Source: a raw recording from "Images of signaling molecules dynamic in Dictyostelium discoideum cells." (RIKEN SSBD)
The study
The authors film starved Dictyostelium amoebae by confocal microscopy (60x/1.35 oil) to compare where and when two chemotaxis signals, soluble guanylyl cyclase (sGC, which makes cGMP) and the lipid PIP3, are found in the cell. Across the collection, cells migrate spontaneously or receive the chemoattractant cAMP as a micropipette gradient, a uniform step or brief uncaged pulses.

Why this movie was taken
It is one of several pulse recordings. Cells starved 5-7 h lack both guanylyl cyclase genes (gc-null, AX3 background) and express GFP-tagged full-length sGC (grey). They sit on glass in a flow chamber with 4 mM caffeine, which blocks their own cAMP production, and 5 nM caged cAMP. One 2 s flash of 405 nm light upstream releases cAMP, which flows past within a few seconds. Flash time is not stored; about 30 s (frame 11) is inferred from companion recordings. The cAMP is not visible and flow direction is unknown. Single plane, 31 frames, 3 s apart, 0 to 90 s. Small field around one cell, enlarged 3x to 0.085 µm per pixel (recorded at 0.254), lightly smoothed, fixed contrast, no bleach or drift correction.

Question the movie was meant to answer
Does the distribution of sGC-GFP in the cell change after a brief cAMP pulse, and if so where, when and for how long?

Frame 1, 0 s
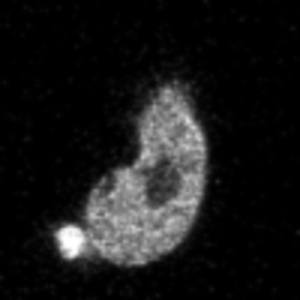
This starved Dictyostelium amoeba senses cAMP through G protein-coupled receptors spread over its surface. In other work, receptor activation drives Ras, PI3K and actin assembly, and also activates soluble guanylyl cyclase (sGC). The cGMP that sGC makes acts through GbpC to promote myosin II filaments, which help suppress side pseudopods and retract the rear. sGC itself has been reported to move between the cytosol and the actin-rich cortex, particularly at the leading edge (PMC11988041). Here sGC-GFP is the cell's only guanylyl cyclase, and caffeine blocks its own cAMP production, so a brief external pulse can test whether, where and for how long the enzyme relocates.

Before the inferred flash, sGC in the bent cell body is mostly cytosolic: GFP fills it with a fine-grained signal and no continuous cortical rim. A large dim oval excludes most of it, probably the nucleus, and a smaller dark area near the edge is probably a vacuole. The cell is already polarized in shape, with one end tapered and the other broad. The outer flank of the tapered end is slightly brighter, perhaps weak cortical enrichment, but one frame cannot establish that or which end leads. At the broad end, a dim bridge connects the body to a small lobe holding sGC at twice the cytosolic level or more. This is probably part of the same cell, such as a pseudopod or tail lobe rich in cortex, although a clinging fragment cannot be excluded.

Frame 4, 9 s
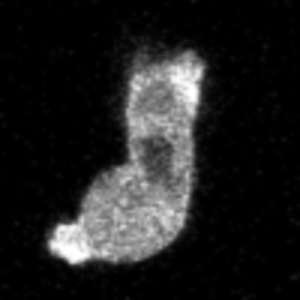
The tapered end now looks like the leading end, and sGC concentrates there and in the rear lobe before the inferred cAMP flash. From 0 to 6 s the enzyme in the cell body stays mostly cytosolic, with only slight brightening along the flank near the tip, while the nucleus shifts a little toward that end and the sGC-rich rear lobe shrinks to about half its size. By 9 s the leading end is longer and blunter, and sGC forms a dense patch filling one front corner, with no comparable rim along the flanks. At the opposite end the rear lobe is larger again, broadly continuous with the cell and just as rich in sGC, which makes a separate fragment unlikely.

The front patch probably reflects a spontaneous pseudopod: its new actin cortex could capture sGC from the cytosol without an external pulse, since Ras can be activated on its own (PMC6432713). Patches at two opposite ends are unlike the whole-cell response expected if cAMP had arrived everywhere, but an earlier flash cannot be excluded. A focal shift may exaggerate both changes, because within the same 3 s the presumed vacuole vanishes and the whole cell looks larger and brighter. Whether sGC stays at the front will help decide.

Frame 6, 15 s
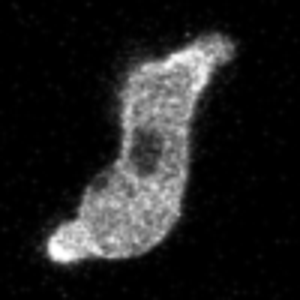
The front is advancing as a pseudopod, and sGC stays enriched there, which supports spontaneous recruitment before the inferred flash. The front corner lengthens and bends outward through 12 and 15 s. At 12 s, sGC spreads more evenly and less intensely through the protrusion. By 15 s it is concentrated in two bands on either side of the protrusion's base, while the new lobe at the very tip is dimmer.

sGC therefore does not simply mark the most advanced membrane. Probably the newest lobe is thin or has not yet built the cortex that holds sGC, while the older cortex behind keeps it. A bleb pushing past existing cortex could look similar, and a tip partly out of focus would also appear dim.

Persistence over 6 s makes focus alone a weaker explanation for the front enrichment. The rear lobe, now continuous with the cell, holds sGC even more strongly than the front, mainly in its outer part, so enrichment by itself does not tell the front from the rear. Between the two ends the enzyme stays largely cytosolic, with no whole-cell recruitment. A small dark vacuole is visible again toward the rear, either refilled or back in focus.

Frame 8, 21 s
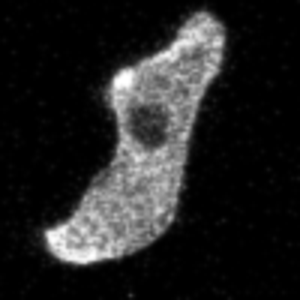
The cell is extending its front before the inferred flash, while sGC shifts between several cortical sites. By 18 s the pseudopod lengthens and turns, and sGC enters its previously dim tip. By 21 s the protrusion is wider and the paired bands at its base have given way to an edge band along one flank. This fits a young lobe gaining cortex that can hold sGC, although better focus could contribute.

At 21 s sGC also forms a compact, intense patch at the opposite front shoulder, which had only a modest rim at 18 s. This may be a competing pseudopod or a local actin patch, but it has barely bulged outward.

The rear lobe loses most of its sGC enrichment at 18 s, when it also turns hazy, so part of the loss may be focus. By 21 s it has merged into a smooth rear end lined by an sGC crescent about as extensive as the earlier patch. Cortical recruitment at the rear is therefore likely, alongside that at the front. Multiple local patches, with cytosol still filled, do not yet resemble a uniform cAMP response.

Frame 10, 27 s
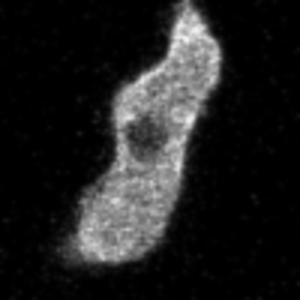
The cell has released most of its local sGC patches and now looks close to the cytosolic baseline, just before the inferred flash. The shoulder patch shrinks by 24 s and is only a weak rim by 27 s, without having become a pseudopod. This fits a short-lived cortical patch or failed competing pseudopod whose binding sites for sGC, probably actin-dependent, were lost within about 6 s.

The rear crescent fades just as fast, mostly by 24 s, as the rear corner withdraws and the end rounds up. A hazy remnant remains outside it, so this end may be lifting or leaving the focal plane; loss of sGC there is less certain than at the shoulder.

The original front meanwhile narrows and extends out of view, with sGC still moderately enriched and spread through the visible protrusion. One front thus persists while its rival fades. A small bright spot beside the nucleus at 27 s is new and unexplained. There is still no whole-cortex recruitment.

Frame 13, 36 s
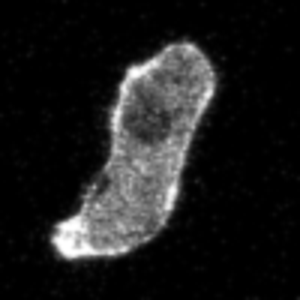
The cell now recruits sGC around nearly its whole cortex, the first change resembling a response to the cAMP pulse. At 30 and 33 s sGC forms only local patches, at the front shoulder, the opposite flank and the rear corner. By 36 s a thin rim, strongest at the shoulder and rear corner, lines about three quarters of the outline while the cytosol dims by nearly a fifth from its 30 s level. That opposite change favours true translocation over a focal shift. Probably cAMP receptors around the surface were activated almost together, and Ras-driven actin assembly created cortical sites that bind sGC. The rim's appearance within one 3 s step, about 6 s after the inferred flash, fits this: in companion recordings with a logged flash, responding cells show their rim 6-9 s after it.

The narrow front dims and withdraws from 30 s, before the rim forms, then rounds up. Its tip retreats by about 1.5 µm per frame between 30 and 36 s. It is already back in view at 30 s, so the withdrawal probably began too early to be caused by the pulse. The rear corner gathers sGC from 30 s and bulges by 36 s, perhaps as a competing pseudopod, making the cell's polarity uncertain.

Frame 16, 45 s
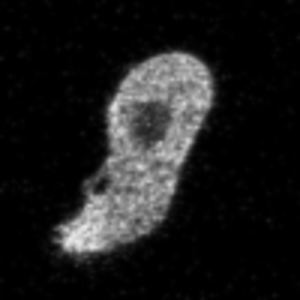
The cell is ending its response: sGC leaves the cortex and refills the cytosol. At 39 s the rim is only slightly weaker and the cytosol is at its dimmest, so recruitment still holds; by 42 s enrichment is faint and covers little more than a third of the outline, and by 45 s it is essentially gone outside the rear. Near-complete recruitment is thus seen in two frames, 36 and 39 s, and lasted between 3 and 9 s. From 42 s, as the rim fades, the cytosol brightens to nearly its earlier level and the sGC-poor nucleus stands out more sharply, which supports return of the enzyme rather than bleaching or simple defocus. Probably Ras signalling and the actin it built are shutting down, removing the binding sites. cAMP washout and adaptation could each explain this; a brief pulse cannot separate them.

The rear corner releases sGC more slowly: its patch is as large at 39 s as at 36 s and still moderately enriched at 45 s. It has not advanced, which argues against a growing pseudopod; its frayed edge instead suggests retraction fibres. The opposite end smooths into a rounded dome as its shoulder patch disappears, consistent with stalled protrusion, perhaps with cortical contraction. Near the rear flank the dark vacuole stands out again, probably a contractile vacuole refilling or returning to focus.

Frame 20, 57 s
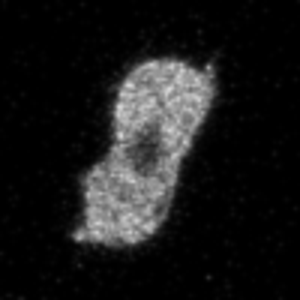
The cell has returned to its cytosolic baseline after the pulse: no sGC rim re-forms between 45 and 57 s, and its cytosol stays evenly filled at about its pre-rim level, so bleaching is minor. Its last enriched site, the rear corner, clears in steps. There sGC gathers into a compact, intense tip at 48 s, shrinks to a spot by 51 s and is almost gone by 54 s, so the enriched area shrinks throughout even though the tip briefly becomes more intense. As that tip narrows and withdraws, leaving a faint remnant and then a small nub, it looks like a retracting attachment; contraction or greater thickness may have briefly concentrated sGC.

The rear half meanwhile broadens into a shoulder where the vacuole had been, without local sGC enrichment, so shape change alone does not require recruitment. The vacuole shrinks by 48 s and is then lost, probably by contractile vacuole discharge, though defocus is possible. The nucleus moves about 2 µm toward this broadening half between 48 and 57 s, perhaps carried by cytoplasmic flow, but no clear new front is established. A thin spike on the domed end at 57 s may be a filopodium or retraction fibre.

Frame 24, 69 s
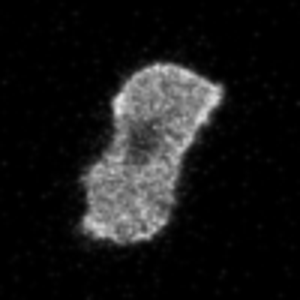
The cell is recruiting sGC to its cortex again, so the return to baseline was only a pause. At 60 s the enzyme is still mainly cytosolic, but by 63 s it has formed a patch at the rear corner, which I called a retracting attachment and which now looks like a recurring recruitment site. By 66 s one corner of the domed end has pushed out into a point lined with sGC. By 69 s sGC runs down that corner's flank, a second patch marks the dome's opposite shoulder, a thin rim joins them, and the rear patch spreads and weakens.

This stepwise, patchy recruitment at both ends could reflect spontaneous Ras and actin activity building competing pseudopods as the cell recovers excitability, or a second phase of the cAMP response. Companion recordings keep the second possibility open: on average their cells also fall below their pre-flash cortical level and then rise again about 30-40 s after the logged flash, and in other work a brief mechanical stimulus is followed by secondary cortical Ras activity (PMC8415421). By 69 s about half the outline is enriched and the cytosol has dimmed by about a sixth, as it also did with the 36 s rim. Here, however, the rim builds over some 9 s rather than within one 3 s step, and stays weaker.

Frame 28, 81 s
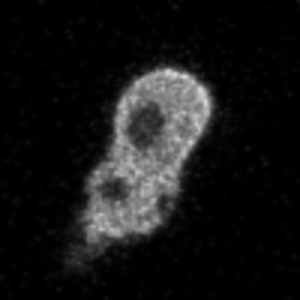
The cell abandons its protrusion at the domed end, while sGC concentrates at the opposite corner. By 72 s the dome's side patches have shrunk, leaving a compact spot at the pointed corner. By 75 s that point is rounding off and its sGC is weak, and by 78 s the spot is gone, as expected when a competing pseudopod loses its actin-rich binding sites. A thin sGC rim persists around the dome, so the enzyme has not fully returned to the cytosol.

The rear corner sharpens at 72 s, then holds an intense sGC patch at 75 and 78 s that disperses by 81 s. A dim extension now reaches beyond this corner's recent outline, which favours a new, thin protrusion over a retracting remnant, though an out-of-focus tail remains possible. This local recruitment probably reflects spontaneous cortical activity rather than a uniform cAMP response.

Two sGC-poor compartments are visible on opposite flanks near this end from 75 s. One lies where the vacuole had been lost by 57 s; it begins as a broad pale area and becomes compact and dark by 81 s, so it is probably the contractile vacuole refilling or coming into focus.

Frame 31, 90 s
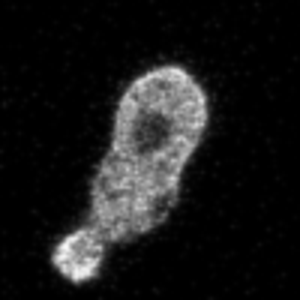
The cell pushes out a new lobe at its former rear corner, with sGC concentrated there, so its polarity may be starting to reverse. The dim extension seen at 81 s gains an intense sGC tip by 84 s, widens into a lobe by 87 s and is rounded by 90 s, joined to the body by a narrower neck. By then sGC lines mainly its outer edge around a dimmer interior, as expected if new actin cortex captures the enzyme; thickness or focus alone would not readily give that pattern. This growth favours a protrusion over an out-of-focus tail, but the lobe stands close to where an sGC-rich lobe stood from 0 to 15 s, so it may be a repeated excursion. The dome has not retreated and the nucleus has shifted less than 1 µm, so the body itself is not yet following.

A rival point on the dome holds sGC at 84 and 87 s, then flattens and loses most of it by 90 s, leaving a thin rim. The more distinct vacuole shrinks at 84 s and is lost by 87 s, probably by discharge.

This local, growing enrichment contrasts with the brief, near-uniform rim at 36 s, the best candidate for the pulse response. It probably reflects spontaneous Ras and actin activity.

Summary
This starved amoeba keeps sGC in an exchangeable cytosolic pool that its cortex captures briefly. In other work, Ras activity and actin assembly create such sites, and the cGMP made there promotes myosin II filaments; none of these was imaged here.

At 0 s sGC was mainly cytosolic, except in a small, bridged lobe at the rear that held at least twice the cytosolic level. From 9 to 21 s it gathered at an advancing pseudopod, a front shoulder and, apart from a dip at 18 s, the rear, then mostly dispersed by 27 s. These local patches probably reflect spontaneous activity. From 30 s the front withdrew. At 36 s sGC formed a rim around nearly the whole cell, strongest at the rear corner and shoulder, while the cytosol dimmed. The rim still held at 39 s, was patchy at 42 s and essentially gone by 45 s, as sGC refilled the cytosol; the rear corner cleared by about 54 s.

Patchy recruitment returned from 63 s, with a thin, weaker rim at 69 s. By 90 s the former rear had put out a rounded, sGC-lined lobe, probably a new pseudopod, though the cell body had not followed it.

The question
Partly answered. sGC clearly relocates: around 36 s it moves from the cytosol to nearly the whole cortex, unevenly, and it returns by 45 s. About three quarters of the outline is enriched at 36 s, against no more than a quarter in any earlier frame; near-complete recruitment lasts between 3 and 9 s. Opposite changes in rim and cytosol support true translocation. This is the best candidate for the pulse response, about 6 s after the inferred flash at 30 s.

Companion recordings with a logged flash support this. In eight of ten cells cortical enrichment 6-9 s after the flash exceeded every earlier value for that cell, though often weakly, and it was mostly gone by about 15 s.

This movie alone cannot prove cause or delay, because its flash time is unrecorded and cAMP is unseen. Local patches at 9-24 s and renewed recruitment at 63-90 s show that sGC also relocates outside this episode. A no-flash control would still be needed for the late events.

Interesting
1. One corner recruits sGC repeatedly (0-15, 21, 30-48, 63-66, 75-78 and 84-90 s), forming a lobe at the start and again at the end. It may keep a local cortical memory, as models of pseudopod placement propose (PMC3310873), or an adhesion that favours actin assembly. Moderately sure of the recurrence, less of the cause; z-stacks with actin and Ras reporters, with and without latrunculin, would test it.

2. The front withdraws from 30 s, before the 36 s rim. Its tip is already back in view at the inferred flash, so the pseudopod may simply have failed; alternatively the flash came earlier than inferred, or the pulse only speeded the withdrawal through contraction. Companion cells shorten after the flash in some cases but not in others. Low confidence; record the flash time, image myosin II together with sGC, and compare catalytically dead sGC.

3. sGC recruitment recurs from 63 s, roughly 30 s after the first rim, but is weaker and patchier. Companion cells on average also dip below their pre-flash level about 20 s after the flash and rise again at 30-40 s. This could be a second phase of the response, or excitability returning after a refractory period. Low confidence; compare many cells with no flash, one flash and paired flashes at varied intervals.

